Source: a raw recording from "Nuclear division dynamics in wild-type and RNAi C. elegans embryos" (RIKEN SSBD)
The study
A collection of 3D time-lapse recordings of early C. elegans embryos, either wild type or with one gene silenced by RNAi, made to measure nuclear division dynamics.

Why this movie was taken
It is one recording of many, not chosen for what it shows, and may be uneventful. It shows one embryo after RNAi of T12D8.6; the record does not say what the gene does or how well it was silenced. Imaging is label-free DIC, so there is no fluorescent marker and grey levels reflect optical relief, not the amount of any molecule. The six panels are six focal planes of the same embryo, 3.5 µm apart, in reading order; a nucleus can pass from one panel to the next, and material between or outside these planes may be missed. Stated scale 0.158 µm per pixel; no scale bar. There are 180 frames, 40 s apart, from 0 to 119.3 min; time since fertilisation is not recorded. Anterior is not marked. Each frame was shrunk and divided by its median brightness, so overall brightness changes are not meaningful. 27 frames are missing and appear black; these are not events.

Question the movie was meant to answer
When and where do nuclei divide in an early embryo after RNAi of T12D8.6, and does this differ from wild type?

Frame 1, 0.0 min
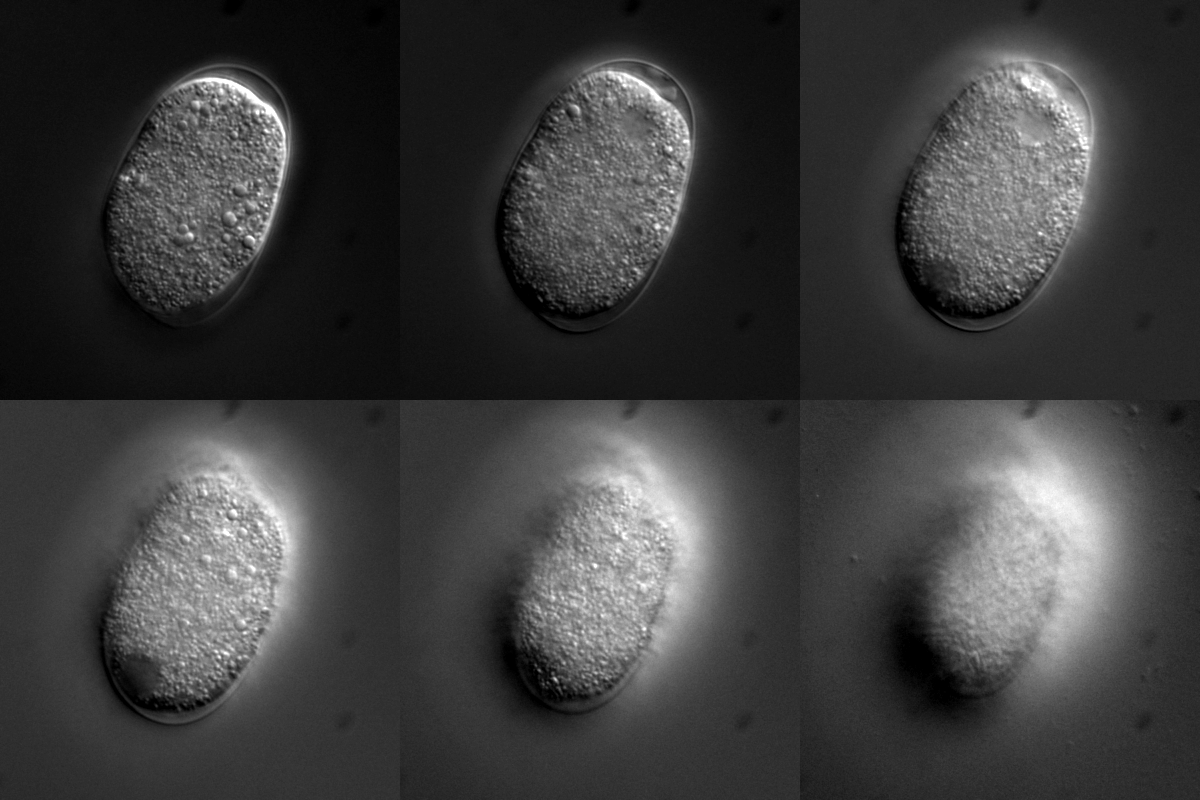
This is a one-cell C. elegans embryo before its first division: a single yolk-filled cell inside its eggshell, with no cleavage furrow across it. Granules excluded from nuclei and spindles leave smooth areas in DIC, so the nuclear cycle can be followed without a label. Two such clearings lie near opposite ends, in the middle focal planes. They are probably the two parental pronuclei, formed after meiosis. The one beside the wider gap under the shell, where a small body that may be a polar body sits, is probably the oocyte pronucleus. The other, close to the cortex at the far end, would then be the sperm pronucleus, making that end the likely posterior.

In wild type, sperm centrosomes help set the PAR polarity axis and organise microtubules. Dynein draws the pronuclei together, and the joined pair centres and rotates before the spindle forms. Cortical pulling then shifts the spindle posteriorly, giving a larger AB and a smaller P1, and AB divides first. The recording tests whether T12D8.6 RNAi alters the timing or placement of these divisions. So far, two separate clearings suggest that meiosis has ended and pronuclear meeting lies ahead; one frame cannot show a defect.

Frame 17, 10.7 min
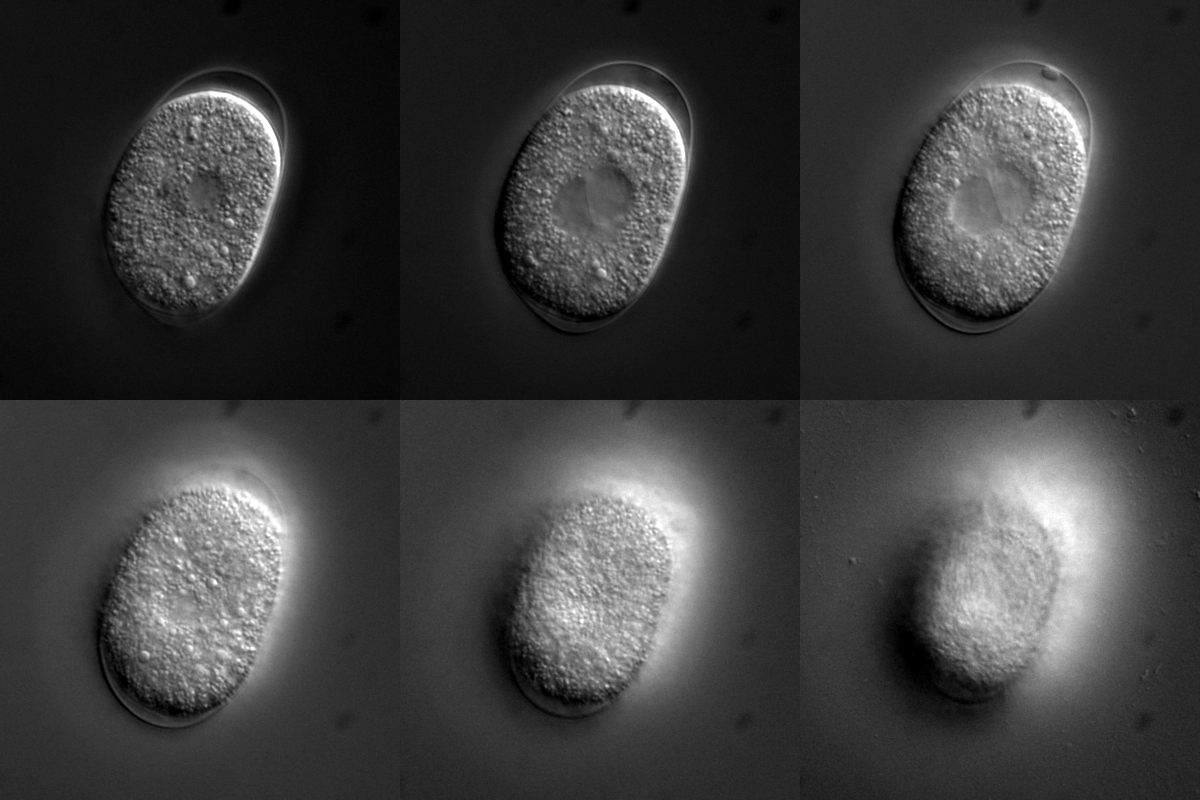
The two pronuclei have met, centred and begun preparing for the first mitosis. The oocyte pronucleus moved slowly at first, then crossed about a quarter of the embryo's length, roughly 10 µm, between 3.3 and 5.3 min. The sperm pronucleus advanced much less, so they were touching in its half by 6.7 min, supporting that end as posterior. In wild type, dynein carries the oocyte pronucleus along sperm-aster microtubules and accelerates it as they engage.

Meanwhile, the cortex pinched into a deep pseudocleavage furrow, most pronounced at 3.3–5.3 min. It relaxed without dividing the cell, as expected when anterior actomyosin contractility transiently builds up during polarisation.

By 10.7 min both pronuclei are large and pressed together near the centre. They met stacked along the long axis but now lie side by side across it, so the pair has turned. The centrosomes, probably at the ends of their shared boundary, would then approach the long axis. Both envelopes still look intact, and no step visibly departs from wild type.

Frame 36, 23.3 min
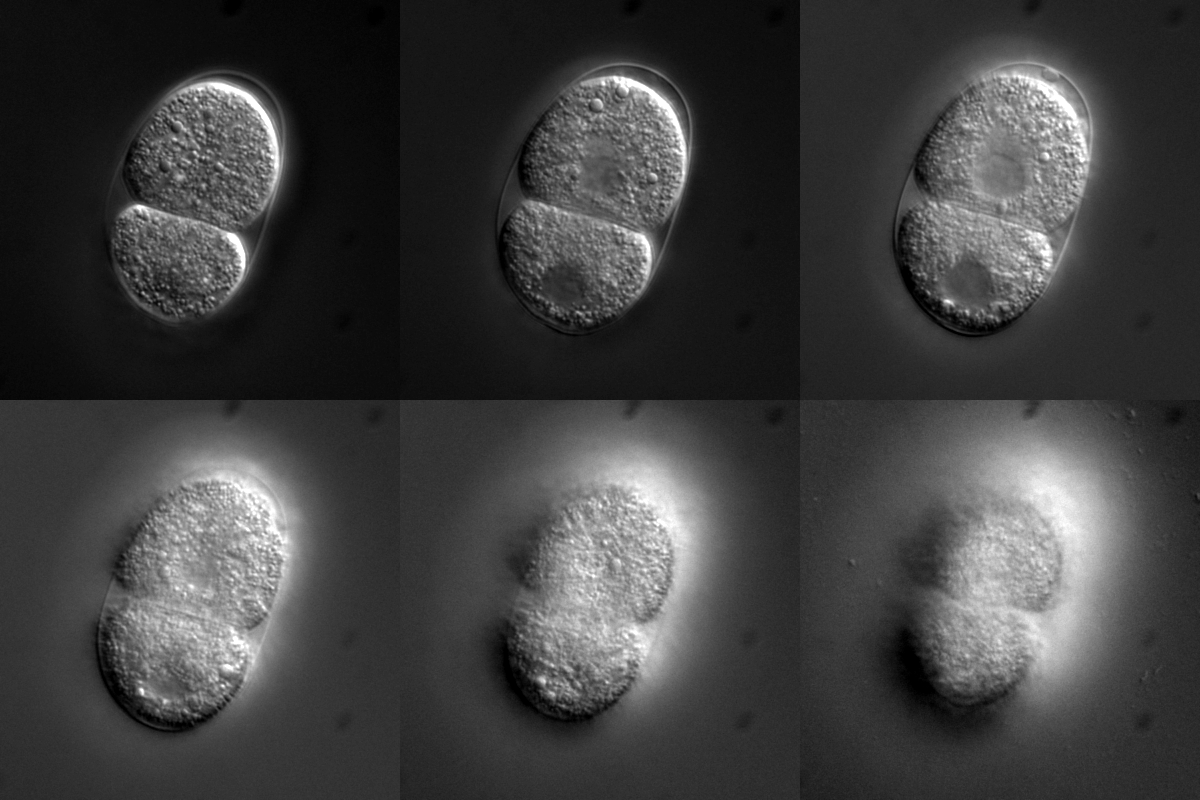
The zygote has completed its first mitosis and divided asymmetrically, and both daughters have rebuilt interphase nuclei. The paired pronuclei still form a broad clearing at 12.7 min. It is shrinking and irregular by 13.3 min, and by 14.7 min it has given way to a granule-poor zone along the long axis, so nuclear envelopes probably broke down in between and a spindle formed. From 15.3 to 16.7 min the clear zone stretches lengthwise with a clearing at each end, as expected when anaphase carries the asters apart. The cortex indents at 16.7 min, deep furrows pinch in from both sides by 18.0 min, and a complete boundary crosses the cell by 19.3 min.

The furrow closes about 57% of the way from the anterior end, leaving a larger cell beside the polar body, probably AB, and a smaller P1. This fits PAR-dependent cortical pulling displacing the spindle, although chromosomes and the exact spindle centre are not resolved. The daughter nuclei start as small or irregular clearings and by 23.3 min are rounder, as expected when envelopes re-form, chromatin decondenses and nuclei import protein. The AB nucleus also moves away from the boundary, while P1's lies toward the posterior. Neither daughter has re-entered mitosis, and no clear defect appears.

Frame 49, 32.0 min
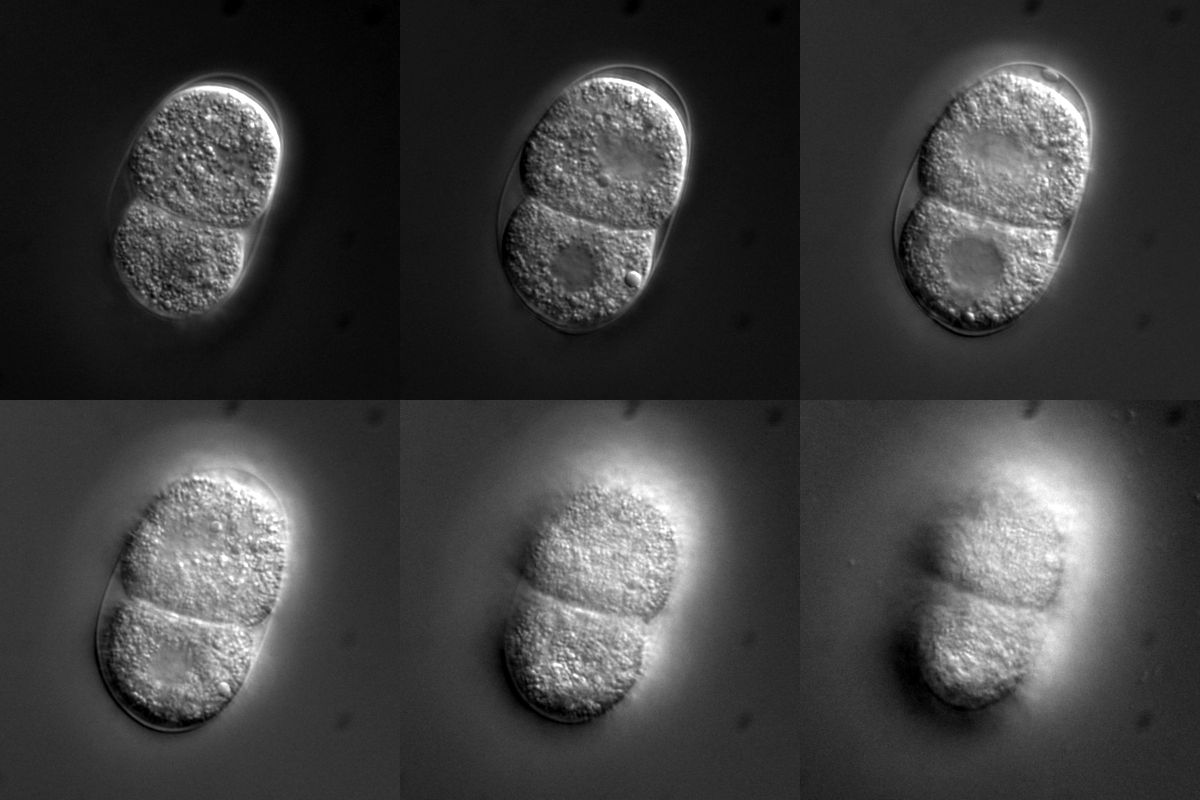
AB has entered mitosis ahead of P1. Its nucleus moved to the cell's middle and was large and round by 26.0 min. The outline was still recognisable at 29.3 min but indistinct by 30.7 min, so the envelope probably broke down around then. By 32.0 min a broad granule-poor zone spans AB crosswise, toward one flank in a shallower plane and the opposite flank in a deeper one. This suggests a spindle lying across the embryo's long axis and tilted in depth. No AB furrow is visible yet, so chromosome segregation cannot be called.

P1 still holds a round, intact nucleus, which has enlarged and shifted from the posterior toward the cell centre. Its centrosomes may be rotating onto the long axis, as in wild type, but this is not resolved. In wild type, AB's lead reflects PAR-dependent enrichment of PLK-1 and CDC-25 and a stronger checkpoint delay in P1. That order and AB's transverse axis appear preserved here, arguing against a gross polarity defect.

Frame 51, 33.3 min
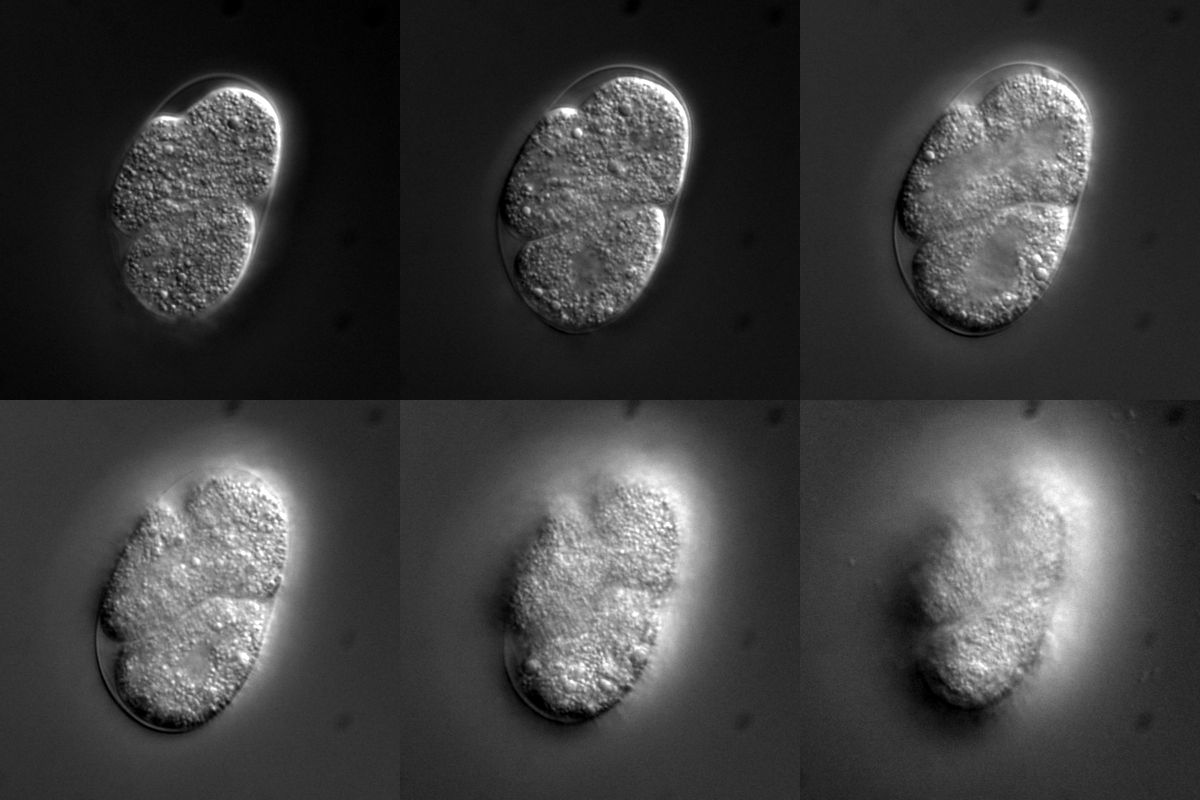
AB is in late anaphase or telophase and has begun cytokinesis, within 80 s of showing no furrow. Its granule-poor zone now stretches nearly from flank to flank, as expected when anaphase elongation carries the asters apart, although chromosomes are not resolved. A furrow notches the anterior surface in several planes, with no matching indentation visible on the P1 side. Such one-sided ingression is common in wild type. It probably reflects RhoA-driven actomyosin contraction positioned by the spindle.

The division axis has also skewed. One AB half pushes posteriorly along one flank, tilting the AB–P1 boundary and crowding P1 toward the other. Both ends of the clear zone now share a middle plane, so the earlier depth tilt has lessened. The displaced half is probably the future ABp, marking dorsal, because the eggshell forces the elongating cell to slant.

P1's clearing has become elongated and less sharply bounded, suggesting mitotic entry, but intact furrow and envelope stages cannot yet be timed exactly. AB still leads.

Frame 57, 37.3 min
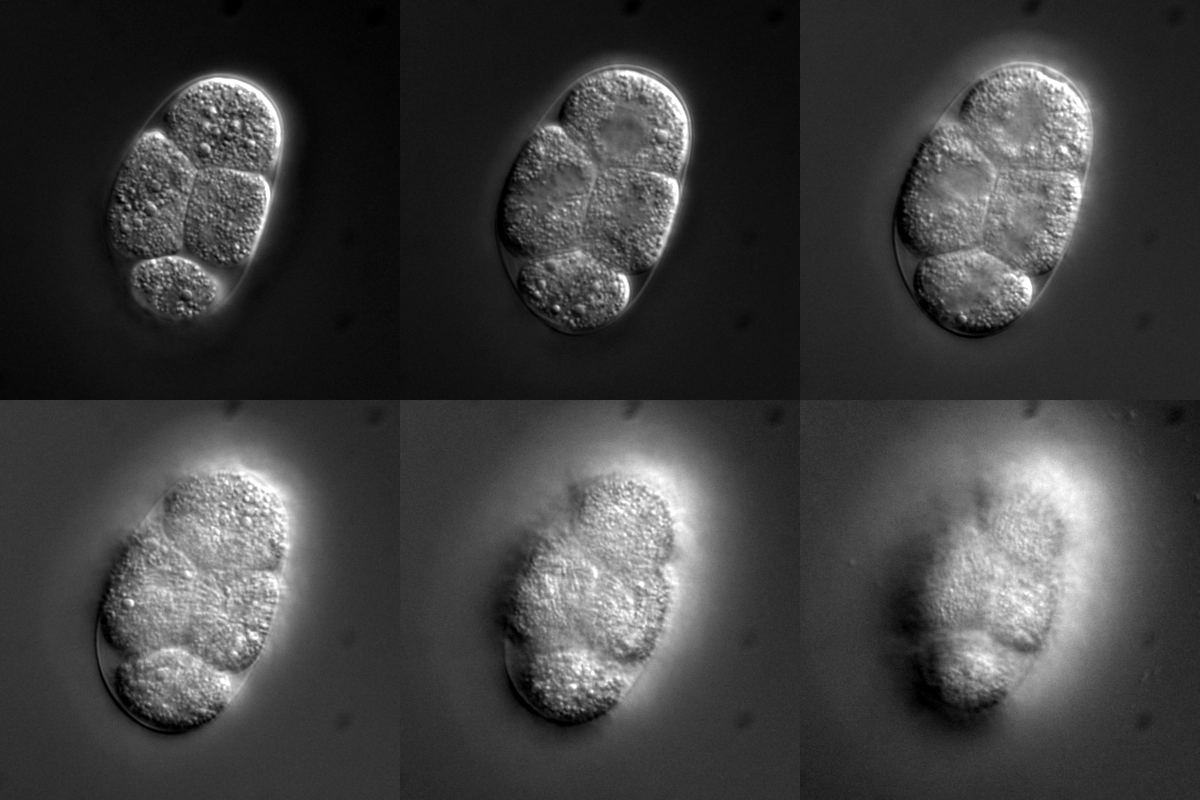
The embryo has become four cells: AB finishes cytokinesis first, and P1 divides close behind. AB's anterior furrow deepens from 33.3 min, and a boundary separates its daughters across the sharper planes by about 35.3 min. By then P1's nucleus has been replaced by a clear zone stretched along the embryo's long axis, which lengthens at 34.7–36.0 min as expected for anaphase. At 36.7 min P1 has no clear boundary across it in the sharper planes, but at 37.3 min one is complete, so its furrow closed rapidly. The lag between the two divisions is only a few minutes, as in wild type. P1 divided roughly along the long axis, leaving a smaller P2 at the posterior and a larger EMS, consistent with polarity being kept in the germline lineage.

The cells form the wild-type rhombus: ABa anterior, EMS and ABp on opposite flanks, and P2 touching both. This supports ABp, and therefore dorsal, on the flank named earlier. In wild type, P2 contact lets APX-1 activate Notch in ABp and Wnt/MOM-2 polarise EMS; neither signal is visible here.

ABa and ABp already show rounded nuclear clearings, so their envelopes have probably re-formed. EMS and P2 have only vaguer clear zones, as expected of later mitotic exit.

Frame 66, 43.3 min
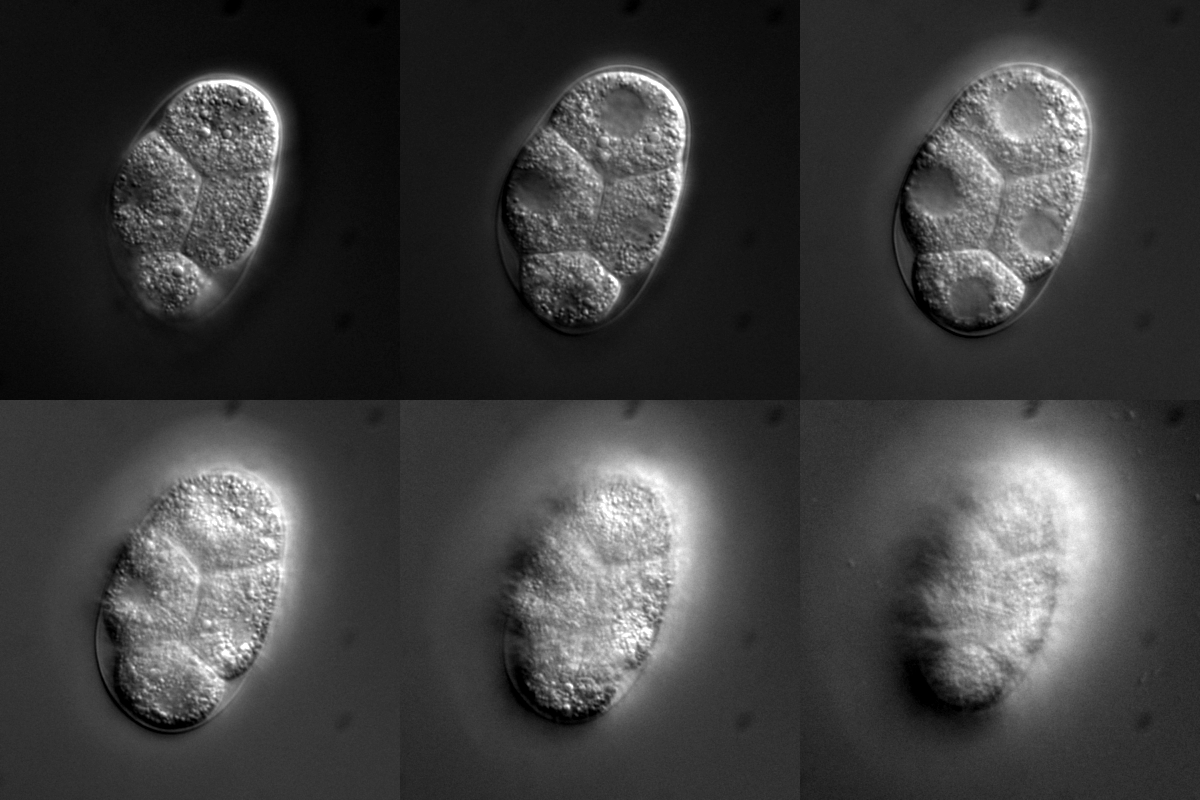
All four blastomeres have now returned to interphase, P1's daughters following AB's as expected from their later mitotic exit. ABa and ABp nuclei are distinct and growing by 39.3 min, while EMS and P2 have only hazy clearings. Both gain round, bounded nuclei by about 41.3 min, and these sharpen by 43.3 min. Re-formed envelopes importing protein, with decondensing chromatin, probably explain this. EMS's nucleus lies off-centre toward P2 and the outer surface, whereas ABp's lies near the dorsal surface. Centrosome microtubules probably set these positions, but asters are not resolved.

The cells have also spread against one another. Rounded edges and deep notches give way to straight, angular boundaries, and EMS lengthens toward P2. Mitotic cortical tension is probably relaxing, letting adhesion enlarge contacts within the tight shell. This would extend the surfaces used for P2's signalling in wild type.

No cell has visibly re-entered mitosis, and the rhombus persists, so the four-cell stage shows no clear defect.

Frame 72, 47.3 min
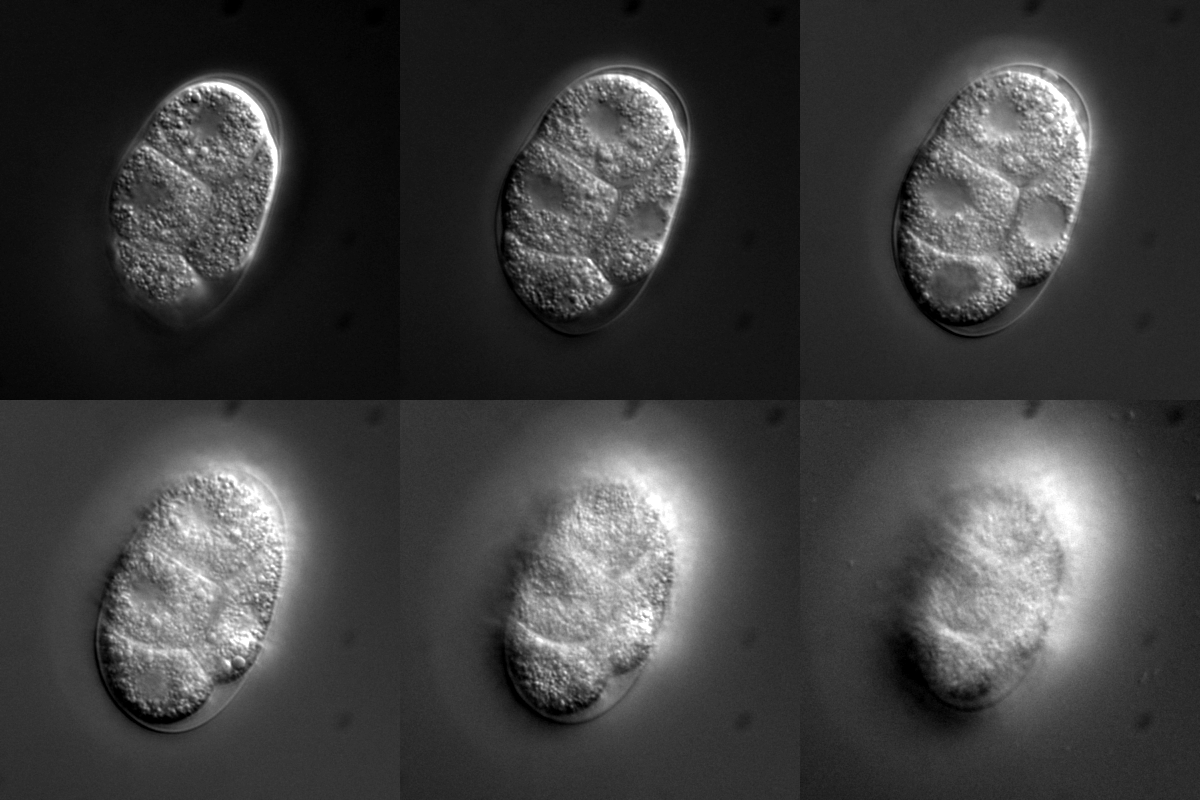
The four blastomeres remain in interphase or early mitotic preparation, while the cell group shifts inside the eggshell. Mostly between 44.0 and 46.0 min, P2 and ABp settle against the dorsal-posterior shell, closing the gap there, while space opens beside anterior ABa and around the EMS–P2 notch. ABp also reaches farther between ABa and EMS. Because the ABa and EMS nuclei become clearer in shallower planes, the embryo has probably rolled or tilted slightly; changing cortical tension and adhesion may contribute, so not all the shape change need be active crawling.

The ABp nucleus moves inward from the dorsal surface, as expected if microtubules recentre it before division. By 47.3 min the ABa and ABp outlines look softer, whereas EMS and P2 keep distinct nuclei. The AB daughters may be nearing prophase first, as in wild type, but ABa's depth shift could also blur its outline. No envelope breakdown, spindle or furrow is clear, and all four contacts of the rhombus appear retained.

